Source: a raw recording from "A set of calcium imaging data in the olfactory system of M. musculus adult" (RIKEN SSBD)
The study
Two-photon GCaMP imaging in living adult mice of olfactory sensory neurons (OSNs; cell bodies in the epithelium, axon terminals in the bulb) and of mitral/tufted cell dendrites in glomeruli, during controlled nasal airflow and odor presentation. Series vary airflow rate, odor, dilution, and periodic versus continuous airflow.

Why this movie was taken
It is one trial (field anterior2, trial 4) of the airflow-rate series, at rate 100 (probably mL/min), with no odor listed. It shows OSN axon terminals in olfactory bulb glomeruli; the GCaMP variant is not recorded. Both panels show the same 509 x 509 µm field (1.99 µm per pixel). Left: fluorescence in gray, fixed contrast, lightly smoothed. Right: dF/F against the mean of 0-9 s, blurred by 4 µm: black no change, red to yellow to white increases (+12%, +32%, +60% or more), blue to cyan decreases (-10%, -20%). There are 104 frames, 0.429 s apart, each a 3-frame running mean, covering 0-44.2 s. Stimulus times are not recorded; an onset near 13 s is only inferred from sampled trials of the series, and the offset is unknown. There is no motion or bleaching correction, and detector offset is not subtracted. Sniffs cannot be resolved; fast flicker or banding may be aliasing.

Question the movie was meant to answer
Does nasal airflow at this rate, without a listed odor, change calcium in OSN axon terminals, and if so where and when?

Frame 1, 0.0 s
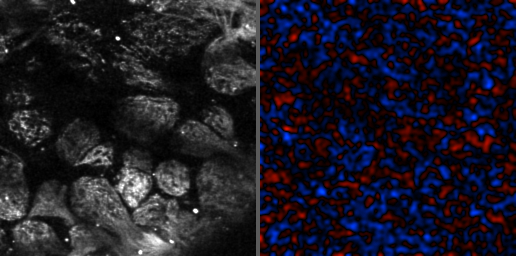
Olfactory sensory neurons send their axons from the nasal epithelium to the bulb surface, where terminals of neurons expressing the same odorant receptor converge into glomeruli. Here those terminals form rounded, fibrous territories roughly 60-120 µm across, while looser strands nearby are probably axon bundles of the olfactory nerve layer running toward their targets. The dark gaps probably hold blood vessels and the unlabelled juxtaglomerular cells that surround each glomerulus.

When receptors in the cilia are activated, cAMP opens cation channels, and chloride efflux amplifies the depolarization. Spikes then reach the terminals, open voltage-gated calcium channels and trigger glutamate release onto mitral and tufted cells. GCaMP reports that presynaptic calcium. From other work, many of these neurons also respond to mechanical stimulation, so airflow without a listed odor could drive them, although trace odorants in the air could do the same.

For now the terminals appear to be at rest. Glomeruli differ in resting fluorescence, which could reflect GCaMP expression, depth or basal calcium, so a brighter one is not necessarily more active. The dF/F map is a fine patchwork of small rises and falls that ignores glomerular borders, as expected of noise; no glomerulus responds as a unit.

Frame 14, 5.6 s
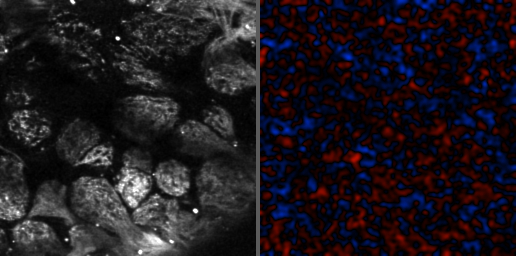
The OSN terminals stay at rest: no glomerulus rises or falls as a unit over these 5.6 s, and the fibrous texture and relative brightness of each one are unchanged. The faint excess of small increases among the lower glomeruli now crosses their borders and was absent a second earlier, so it looks like noise rather than shared presynaptic calcium entry. Small neighbouring rises and falls within the coarse-stranded glomerulus at the left do not persist either, and could come from slight tissue movement.

A quiet map does not mean silent axons. From other work, OSNs fire spontaneously at low rates; if those spikes are unsynchronised, calcium averaged over many converging terminals would stay nearly flat. Any breathing-locked activity would be smoothed or aliased here. Because this interval lies within the reference period, a steady resting drive would also be subtracted. It therefore serves as the baseline for judging a later airflow response.

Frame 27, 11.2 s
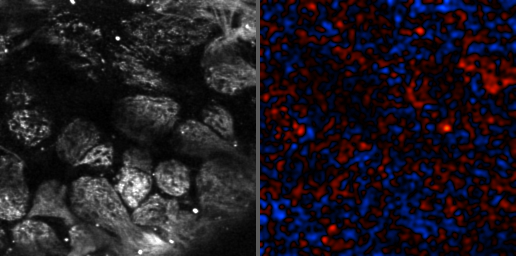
Most OSN terminals remain near rest, but one glomerulus now departs weakly from baseline. In the large fibrous glomerulus at the upper right, below the converging axon bundles, scattered small increases at about 10 s become a broader patch by 11.2 s, roughly matching its lower lobe. The change is about +2% averaged over the glomerulus, with local peaks near +10%, and its fibrous texture is unchanged.

Because OSNs sharing a receptor converge on one glomerulus, a rise confined within its borders would fit many of those axons firing more together. It comes before the inferred airflow onset near 13 s, so it could be spontaneous or breathing-related activity, an earlier onset than inferred, or slight tissue drift. It needs to persist or grow before I would call it a response.

The small meshed glomerulus near the centre brightens by only about 3% and intermittently, probably from noise, movement or unresolved breathing-locked input. Paired rises and falls at the coarse-stranded glomerulus on the left still favour movement. There is no field-wide presynaptic calcium rise yet.

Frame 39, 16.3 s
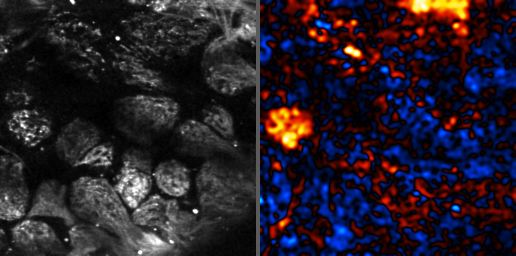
A few groups of OSN terminals now take up calcium while most stay near baseline, so the drive is selective. The coarse-stranded glomerulus at the left rises as a unit between 13.3 and 14.2 s, peaks near +33% on average at 15.0 s, with its strongest strands above +45%, and is already down to about +23% by 16.3 s. A short segment among the upper strands, perhaps a few axons, rises with it to about +40% and holds, while a territory cut by the top edge climbs more slowly and reaches +33% by 15.9 s. The ribbed lower glomerulus rises about 12% by 14.6 s and is nearly back to baseline by 16.3 s; the small meshed one reaches only about +6%.

The timing fits the inferred airflow onset. Receptor-specific mechanosensitivity or trace odorants could explain the selectivity; the brief responses could reflect adaptation or presynaptic inhibition, but the movie cannot distinguish these. From about 15.4 s the tissue also shifts by roughly half a micrometre. Most weak decreases that start then cross glomerular borders, so drift is as likely as suppression; a bottom glomerulus is already about 7% down within its own outline.

The earlier upper-right rise had vanished by 12.9 s and was not sustained.

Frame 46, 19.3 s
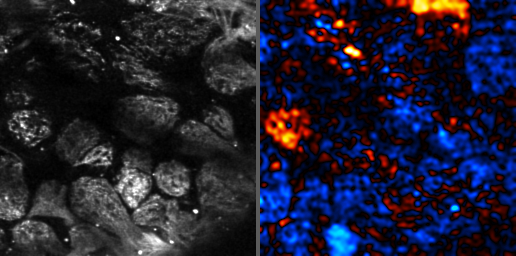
The responding OSN terminals now diverge. The coarse-stranded glomerulus falls from about +23% to +13% between 16.3 and 19.3 s, while the top-edge territory and the short strand segment hold near +30% and +40% until about 18.9 s and only then begin to ease. GCaMP signals usually decay within a second or two, so these plateaus probably reflect continuing calcium entry. The slow decline could come from receptor adaptation or presynaptic inhibition; an end to airflow is less likely while the other territories hold.

Elsewhere, presynaptic calcium may be falling below rest, and some decreases follow glomerular borders: the large upper-right glomerulus averages about -5% by 18.9 s, and the bottom one deepens to about -16%. Glomerulus-specific loss of ongoing firing, or GABA and dopamine acting on terminals, could do this. Uniform bleaching would not explain the differences. Focal drift could, because the half-micrometre shift that accompanied the start of the bottom glomerulus's dip persists and several small bright puncta have dimmed too.

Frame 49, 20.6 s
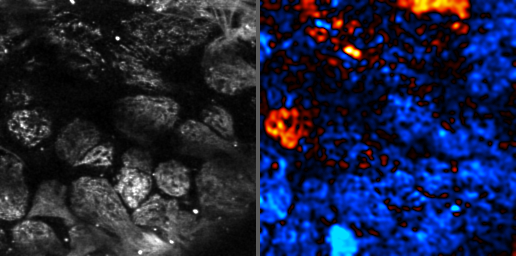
Calcium appears to fall below baseline in many non-responding OSN terminals, while the responsive groups stay elevated. Between 19.3 and 20.6 s, a decrease of roughly 4-8% spreads across most lower glomeruli, replacing scattered small rises, and the bottom glomerulus becomes more uniformly reduced, close to -20%.

A shared loss of tonic or breathing-driven firing could lower presynaptic calcium in many glomeruli, as could GABA released by juxtaglomerular cells. However, a slight focal shift or increased blood absorption could also dim many glomeruli together. Thin rises along glomerular rims and paired changes at a bright spot point to some movement. The upper-right decrease now spreads into the axon bundles, weakening my glomerulus-specific reading there; the bottom glomerulus remains the better candidate for local suppression.

The coarse-stranded glomerulus holds near +12%, while the top-edge territory falls from about +27% to +21% and the short strand segment from +37% to +33%. These losses are gradual and all three stay well above the dimming tissue, so some drive to these axons probably continues.

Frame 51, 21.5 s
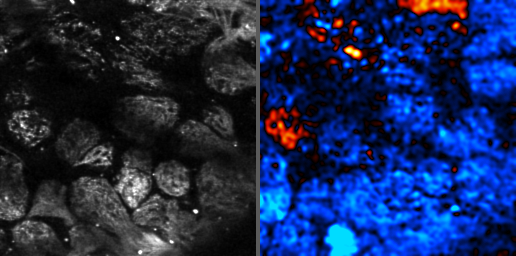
The apparent drop below baseline in OSN terminals deepens almost everywhere at once, so the responders' simultaneous fall cannot be read simply as their own loss of calcium. Between 20.6 and 21.5 s the top-edge territory eases by about 5 percentage points, to +16%, the coarse-stranded glomerulus by about 4, to +8%, and the short strand segment by about 2. Most lower glomeruli lose about 3 points over the same second, reaching about -9%, so a shared change could account for much of this. The three groups nevertheless remain above baseline, so some calcium entry probably continues, though the airflow offset is unknown.

The decrease also reaches the upper strands and touches -20% in part of the left-edge glomerulus. A shared loss of tonic firing or presynaptic inhibition could do this. The paired change at the bright spot hardly alters, arguing against growing sideways drift, but several small bright puncta also dim, so focal drift or blood absorption could be dimming everything. The near-zero gaps cannot settle this, because unsubtracted detector offset mutes dF/F in dark tissue.

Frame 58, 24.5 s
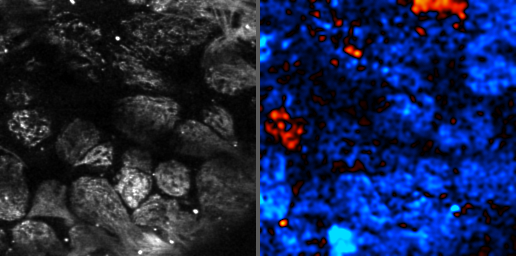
The OSN terminals outside the responding groups begin drifting back toward baseline. Their decrease peaks around 21.9-22.3 s, at about -9% in the lower glomeruli and -12% in the upper-right one, when it briefly outlines several lower glomeruli, then becomes shallower and patchier by 24.5 s. This partial recovery weakens bleaching as the main cause. It fits tonic firing returning or presynaptic inhibition easing, though a reversible focal shift or blood-volume change would also fit.

The responders do not fall together. The short strand segment, steady near +30% until 23.2 s, drops to about +12% by 24.5 s. Because it dims while most of the field brightens, field-wide dimming cannot explain its decline; its drive is probably waning. The top-edge territory instead eases to about +12% by 22.7 s and then holds, and the coarse-stranded glomerulus levels off near +5%, so some input probably persists in both. Airflow may have ended or the neurons adapted at different rates.

The bottom glomerulus stays at about -20%, so either its suppression outlasts the others' or local tissue has shifted.

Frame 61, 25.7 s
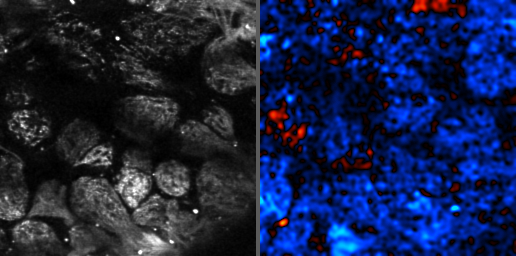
The responding OSN terminals keep losing calcium, so their drive is probably still fading. Between 24.5 and 25.7 s the short strand segment falls from about +12% to +4% and the top-edge territory, after its plateau, drops from +12% to +5%. The coarse-stranded glomerulus also weakens, to about +2%, and breaks into small rises beside falls, so the plateau I described at 24.5 s has not held. The staggered decline could reflect different rates of adaptation or presynaptic inhibition, or stronger peaks simply taking longer to decay after airflow ended.

The bottom glomerulus now recovers too, from near -20% to roughly -15%. A permanent local shift therefore explains its dip less well, while fading inhibition, returning tonic firing or a reversing focal change would fit. Recovery elsewhere is small: the lower glomeruli gain about a percentage point, and the upper-right one stays near -7%. The crescent of increase along the lower rim of the small meshed glomerulus and the persisting paired change at the bright spot suggest residual displacement, so part of the remaining decrease may not be calcium.

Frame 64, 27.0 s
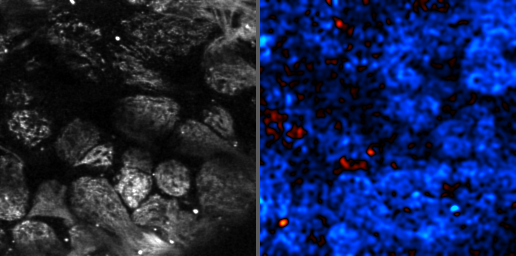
The responding OSN terminals lose their remaining calcium elevation. The top-edge territory falls from about +5% to just below baseline by 27.0 s, continuing a steady decline that began near 24.9 s, and the short strand segment reaches baseline by 26.6 s. The coarse-stranded glomerulus averages zero by 27.0 s; its remaining fragments, up to about +10%, alternate with falls between the strands, as a small sideways shift would produce, so they are weak evidence for axons still being driven. The fall over about two seconds is compatible with input stopping and GCaMP decaying, but adaptation could also do this.

Non-responding glomeruli dim again by a percent or two: the upper-right one returns to about -9%, and decreases fill more of the glomeruli at mid-right. The recovery I described at 24.5 s was therefore only temporary, and bleaching or drift regains weight alongside reduced tonic firing or presynaptic inhibition. The bottom glomerulus goes the other way, easing toward -10%, so its dip follows its own course. The fixed crescent below the small meshed glomerulus still suggests displacement.

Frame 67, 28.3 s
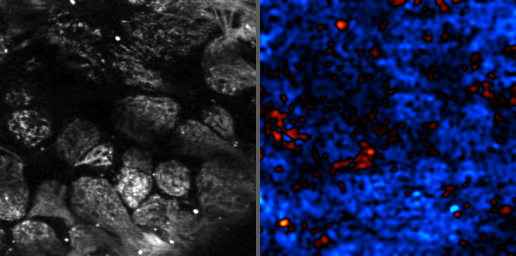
Calcium appears to return toward baseline in some non-responding OSN terminals, but no new glomerular response starts. The upper-right glomerulus climbs from about -9% at 27.0 s to -4% at 28.3 s, and its lower part now carries patches just above baseline, up to about +8%. Bleaching cannot reverse like this, so returning tonic firing or easing presynaptic inhibition is possible. However, the rise hugs the lower rim, and the crescent below the small meshed glomerulus spreads into its right end as the tissue moves slightly, so displacement is at least as likely.

The bottom glomerulus now blends with its neighbours, as its separate dip fades to about -6%. Most lower terminals remain 4-7% below baseline, so recovery is not general.

Among the responders, the coarse-stranded glomerulus averages baseline. Its scattered patches, up to +15%, still lie beside falls, so movement explains them at least as well as a few axons firing. The top-edge territory shows only scattered small rises, with no sign of renewed drive.

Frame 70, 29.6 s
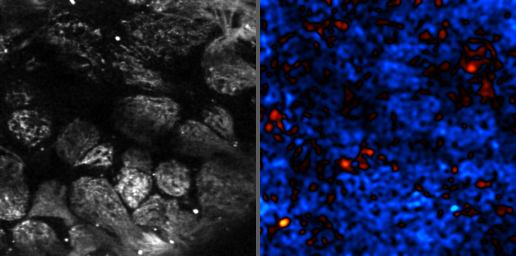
The OSN terminals of the large upper-right glomerulus now probably regain calcium, reversing their earlier decrease. The patches along its lower rim strengthen by 28.8 s, and by 29.2 s a second patch appears in its dimmer upper lobe. By 29.6 s this spreads into a broken, ring-like pattern that brings the glomerulus back to baseline on average, with one spot near +17%. Spread into the glomerulus's interior, while the small meshed glomerulus's crescent shrinks to two spots, makes the tissue shift I favoured at 28.3 s less likely, though a local focal shift remains possible, especially where resting fluorescence is low.

So far this is a recovery rather than a clear elevation, although other glomeruli stay about 5% below baseline. The same glomerulus brightened briefly near 11 s, so spontaneous or breathing-driven firing is plausible. Release from inhibition, or a response to airflow ending, are guesses.

The coarse-stranded glomerulus keeps small rises mainly at its left side, but averages just below baseline, so no clear drive remains there.

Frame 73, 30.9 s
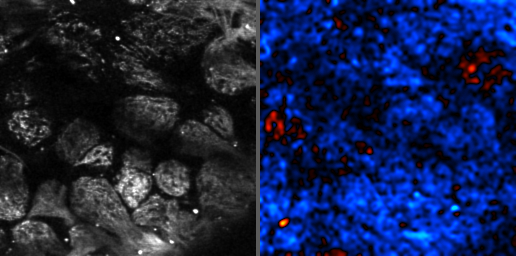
The OSN terminals of one glomerulus now stand out while most others dim again. The upper-right glomerulus stays at baseline on average with a broken set of small rises across its middle, its strongest spot near +16%, reshaped but no stronger, so low-level firing in some of its axons remains plausible. The coarse-stranded glomerulus also keeps its left-sided rise, with small patches spreading toward its right by 30.9 s, but falls between the strands cancel them, so movement can explain this pattern.

Scattered small rises disappear from the lower glomeruli from 30.5 s, leaving a more even drop of roughly 5-7%. The axon bundles above the upper-right glomerulus dim too. Presynaptic inhibition acts at terminals, so it would not readily explain dimmer bundles; bleaching, focal drift, blood absorption or less tonic firing would fit better. The small meshed glomerulus's rim rise nearly vanishes, which supports a partly reversible tissue shift there. No new airflow response begins.

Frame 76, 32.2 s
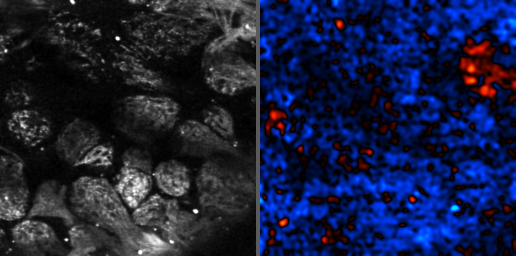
The OSN terminals of the upper-right glomerulus now very probably take up calcium together. From baseline at 30.9 s the glomerulus rises in every frame and its patches join up by 32.2 s, when it averages about +5% with foci near +23%, though part of its right side lags. The axon bundles just above stay dim, so field-wide brightening cannot explain it, and the tissue does not move sideways as it builds. A local focal shift is less likely but not excluded.

Receptor-matched axons firing together would produce this shape. Because it builds long after the first responders faded, it could be spontaneous or breathing-linked activity, release from inhibition, or a delayed or airflow-offset response; without stimulus times these cannot be separated.

The coarse-stranded glomerulus keeps only its left-sided rise, so the rightward patches at 30.9 s were transient. Decreases elsewhere become slightly shallower and patchier by 32.2 s, but the small rises cross glomerular borders or form horizontal rows, favouring movement or aliased breathing over new responses.

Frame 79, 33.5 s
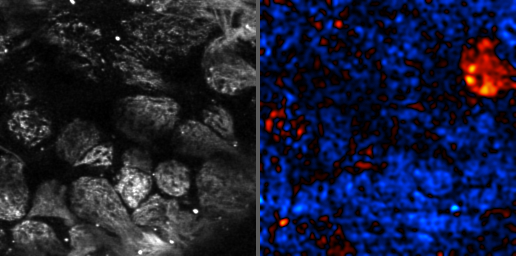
Receptor-matched axons in the upper-right glomerulus are now almost certainly taking up calcium as a group. The lagging right side joins by 32.6 s, and by 33.0 s the rise fills the glomerulus down to its lower border. The gain then slows at an average of about +9%, with most of the interior between +5% and +11% and a few foci just above +30%. Other glomeruli stay 4-5% below baseline, so the contrast with them is larger still. The foci stay fixed on strands that are bright at rest, so they may mark densely labelled terminals, less diluted by background, rather than the most active axons.

Calcium entry outpacing clearance over several seconds suggests sustained or repeated firing rather than one brief burst. The bundles above remain mostly dim, which argues against a general brightening, but the trigger is still unknown.

Elsewhere, no second glomerulus joins. The coarse-stranded glomerulus holds only flickering patches on its left, while lower glomeruli stay mostly 3-7% below baseline, the round one at lower right more evenly.

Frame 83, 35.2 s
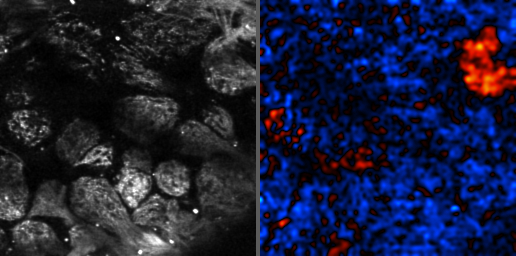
The upper-right OSN terminals hold their calcium elevation, but its pattern shifts within the glomerulus. The average reaches about +11%, most of the interior lying between +7% and +14%, as the build-up levels off. The rise extends into the upper lobe while the middle of the right side falls back, and the strongest left-hand foci weaken after 34.3 s as a new one appears above. Dense labelling alone, which I suggested at 33.5 s, therefore cannot explain the foci. Different axon subsets may be firing in turn, although a small focal change could also redistribute the signal. Maintained elevation still implies continuing calcium entry.

The small meshed glomerulus may be joining. Its rim spots shrink at 33.9 s, then spread inward to a patchy rise, about +3% on average and +11% at most, by 35.2 s. Displacement remains possible, but the paired change at the bright spot does not grow. It rose weakly near 15 s, so renewed drive is plausible.

The coarse-stranded glomerulus keeps small left-sided rises around a near-zero average. The round lower-right glomerulus's decrease becomes patchier, perhaps as tonic firing returns or tissue shifts back.

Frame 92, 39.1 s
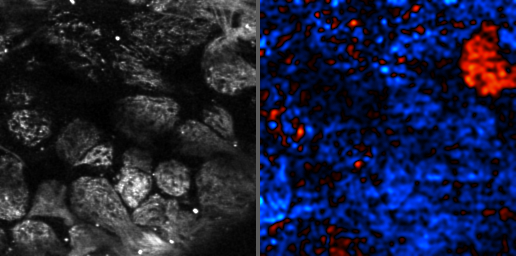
The upper-right OSN terminals sustain their calcium elevation and it evens out. The middle of the right side refills by 36.9 s, while a left-hand focus briefly brightens to nearly +40% and then subsides, leaving the glomerulus near +10% on average at 39.1 s, mostly +7-13%. The shifting pattern I saw at 35.2 s was therefore temporary, and firing now seems broadly shared among these axons. A plateau this long, with surrounding tissue still dim, favours ongoing or repeated input, although its trigger remains unknown.

The small meshed glomerulus did not join it. Its rise becomes compact around 36.0-36.5 s, at only about +4% on average, then shrinks to a few spots, so any drive there was brief. The coarse-stranded glomerulus keeps a fluctuating rise along opposite sides, balanced by falls within it.

The left-edge glomerulus dims from about -4% to -7%, perhaps from reduced firing or presynaptic inhibition, but the arcs along its border suggest displacement. Lower glomeruli at the right dim slightly further by 38.6 s; the straight band crossing them suggests movement or aliased breathing contributes.

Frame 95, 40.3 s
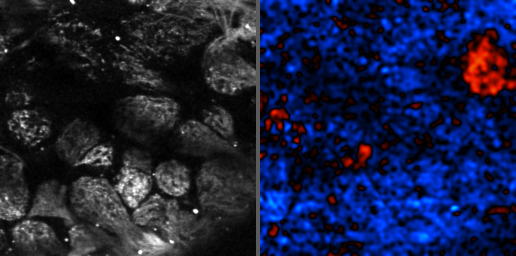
The upper-right OSN terminals begin to lose calcium, most clearly along their right side, while the small meshed glomerulus brightens again. The upper-right rise falls from about +10% to +8% on average, and from 39.9 s gaps open and its right margin retreats. Some of its axons may be firing less; it is too early to call this the end of the plateau.

In the small meshed glomerulus, scattered spots join by 39.9 s into a rise of up to about +15% in its right half by 40.3 s, with a smaller patch at its left end. I called its drive brief at 39.1 s; intermittent activity now fits better. However, a paired fall and rise reappears at the bright spot, and the lower tissue moves down by a fraction of a micrometre. That would favour lower rims, whereas this rise reaches the upper part, so calcium entry is likelier but unproven.

The coarse-stranded glomerulus loses its right-hand focus and keeps its left patches, around a near-zero average. The left-edge glomerulus stays near -7% while the upper strands dim by about a percent, so these small changes need no common calcium cause.

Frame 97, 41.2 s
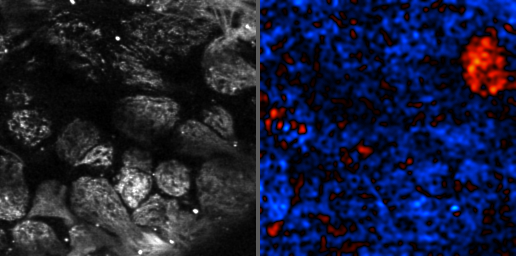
The upper-right OSN terminals keep their calcium elevated, but the loss I noted at 40.3 s is only partly reversed. By 41.2 s most of the gaps have closed and the interior lies mostly at +5-11%, with foci near +24%, yet the average stays near +8%, below the +10-11% of the plateau. Continuing or repeated firing across these axons still fits best, perhaps in slightly fewer of them.

The small meshed glomerulus loses its rise again: it breaks into a ring around its middle at 40.8 s, then shrinks to one small patch and weak fragments. The bright spot keeps its fall above and rise below, a thin decrease follows the upper border of the large fibrous glomerulus among the lower ones, and a crescent of increase forms under the round one, all as a small downward shift would produce. That shift is steady across these frames, however, so it does not explain why the meshed rise fades; intermittent firing remains possible.

The coarse-stranded glomerulus shows rises alternating with a fall between its strands, so movement may contribute there too. Decreases among the lower glomeruli become somewhat shallower, without a clear return to baseline.

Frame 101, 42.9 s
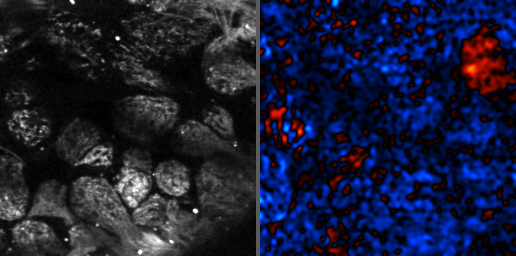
Receptor-matched axons in the upper-right glomerulus are probably losing some of their calcium. Its rise weakens from about 8% at 41.2 s to 6% at 42.9 s, leaving most of the body at +3-7%. A gap in its lower interior stays open for three frames, and the lower foci fade while one left-hand focus holds near +24%. Firing may be waning in some axons, through adaptation, presynaptic inhibition or less input. However, similar gaps closed at 41.2 s, and the glomerulus remains elevated as a unit, so some drive probably continues.

The small meshed glomerulus brightens again by 42.5 s, but only in patches up to about +13% and about +1% on average, within its noise. The paired change at the lower bright spot has meanwhile disappeared, so a downward shift does not explain this return. Sideways movement may: the tissue creeps a further fraction of a micrometre, and the coarse-stranded glomerulus's rises strengthen alongside falls between its strands and at its right border, so that increase is not clearly calcium either.

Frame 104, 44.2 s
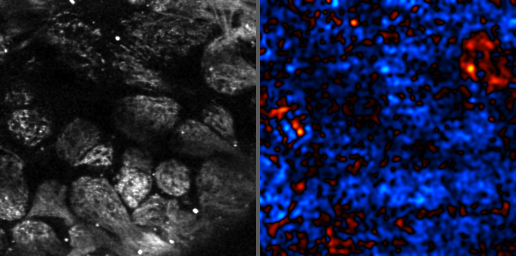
The upper-right OSN terminals keep losing calcium, and this time the loss spreads instead of reversing. The gap seen at 42.9 s widens by 43.8 s, and by 44.2 s the glomerulus averages only about +3%, much of its interior near baseline inside a broken ring of roughly +5-10%. One left-hand focus rises again above +30%. Firing has probably waned in many of these axons, through less input, adaptation or presynaptic inhibition, while a subset may still be driven.

The small meshed glomerulus's rise shrinks to spots by 43.3 s, again brief. The coarse-stranded glomerulus keeps rises beside falls, so movement still confounds it. Below, the decrease deepens in a straight-edged horizontal band crossing several glomeruli, with small rises along its lower edge; aliased breathing or movement explains that better than receptor-specific inhibition.

Over the trial, a few axon groups rose near the inferred onset and returned to baseline by about 27 s, consistent with airflow-evoked drive. The later upper-right rise, which began as recovery from about 27.5 s and stood clearly above baseline from about 32 s, cannot be tied to airflow without stimulus times.

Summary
Olfactory sensory neurons expressing the same receptor send their axons to shared glomeruli, where spikes open presynaptic calcium channels and drive glutamate release. GCaMP reports that calcium. The terminals stayed near baseline until about 13.3 s, apart from a weak, transient upper-right rise near 11 s. The coarse-stranded glomerulus then rose to about +33% on average at 15.0 s (strongest strands above +45%), with a short strand segment (+40%) and, more slowly, a top-edge territory (+33%). The ribbed lower glomerulus rose about 12% and the small meshed one perhaps 6%; both were back near baseline by 16.3 s. The stronger groups declined at different rates and reached baseline by 27 s; later patches in the coarse-stranded glomerulus averaged zero and look largely like movement. Many other terminals fell below baseline, to about -9% near 22 s and then -3 to -6%, and a bottom glomerulus reached about -20%. A half-micrometre tissue shift from 15.4 s and dimming of small bright puncta mean that focus contributes to an unknown extent. The upper-right glomerulus recovered from 27.5 s, rose above baseline from about 32 s, held near +8-11% on average from 33 to 41 s, then waned into a broken ring by 44.2 s.

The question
The movie answers partly. Calcium did change in a few groups of OSN terminals, with onset between 13.3 and 14.2 s: the coarse-stranded glomerulus, the strand segment, the top-edge territory and, weakly, the ribbed lower glomerulus. The 14.2-20.6 s frames show this best against the quiet 0-11 s baseline. The timing fits the inferred airflow onset, so airflow-evoked drive is likely; other work reports airflow responses of receptor-specific size in OSN axons (PMC13116878). Without recorded stimulus times, a no-airflow control or repeats it is not proven. Mechanical stimulation cannot be separated from trace odorants. The late upper-right rise is probably real calcium entry but cannot be assigned to airflow. The widespread decreases remain ambiguous.

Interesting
1. The upper-right glomerulus dips to -5% by 19 s and -12% near 22 s, is still at -9% at 27 s, then recovers and stays above baseline for over 10 s. This could be release from inhibition, an airflow-offset response or spontaneous firing. I am fairly sure of the rise, which sideways displacement does not reproduce, but not of its cause. Repeated trials with varied airflow duration and logged respiration would show whether it follows offset; local GABA-B and D2 receptor block would test inhibition.

2. The bottom glomerulus starts to drop near 15.4 s, before the wider decrease, stays at about -20% from 20.6 to 24.5 s and is back at baseline by 32 s. Bleaching alone cannot explain that reversal; locally reduced firing or presynaptic inhibition could. My confidence is low, because the drop starts with the tissue shift and focus may have changed. A calcium-insensitive red label, volumetric imaging and the same receptor block would separate these.

3. The responders fade at different rates: the coarse-stranded glomerulus from 15 s, the top-edge territory from about 19 s in two steps, and the strand segment mostly after 23 s. Their neurons may differ in adaptation or airflow sensitivity. I am confident of the difference, not of its cause. Imaging somata and terminals of receptor-identified neurons under filtered, stepped airflow would test it.

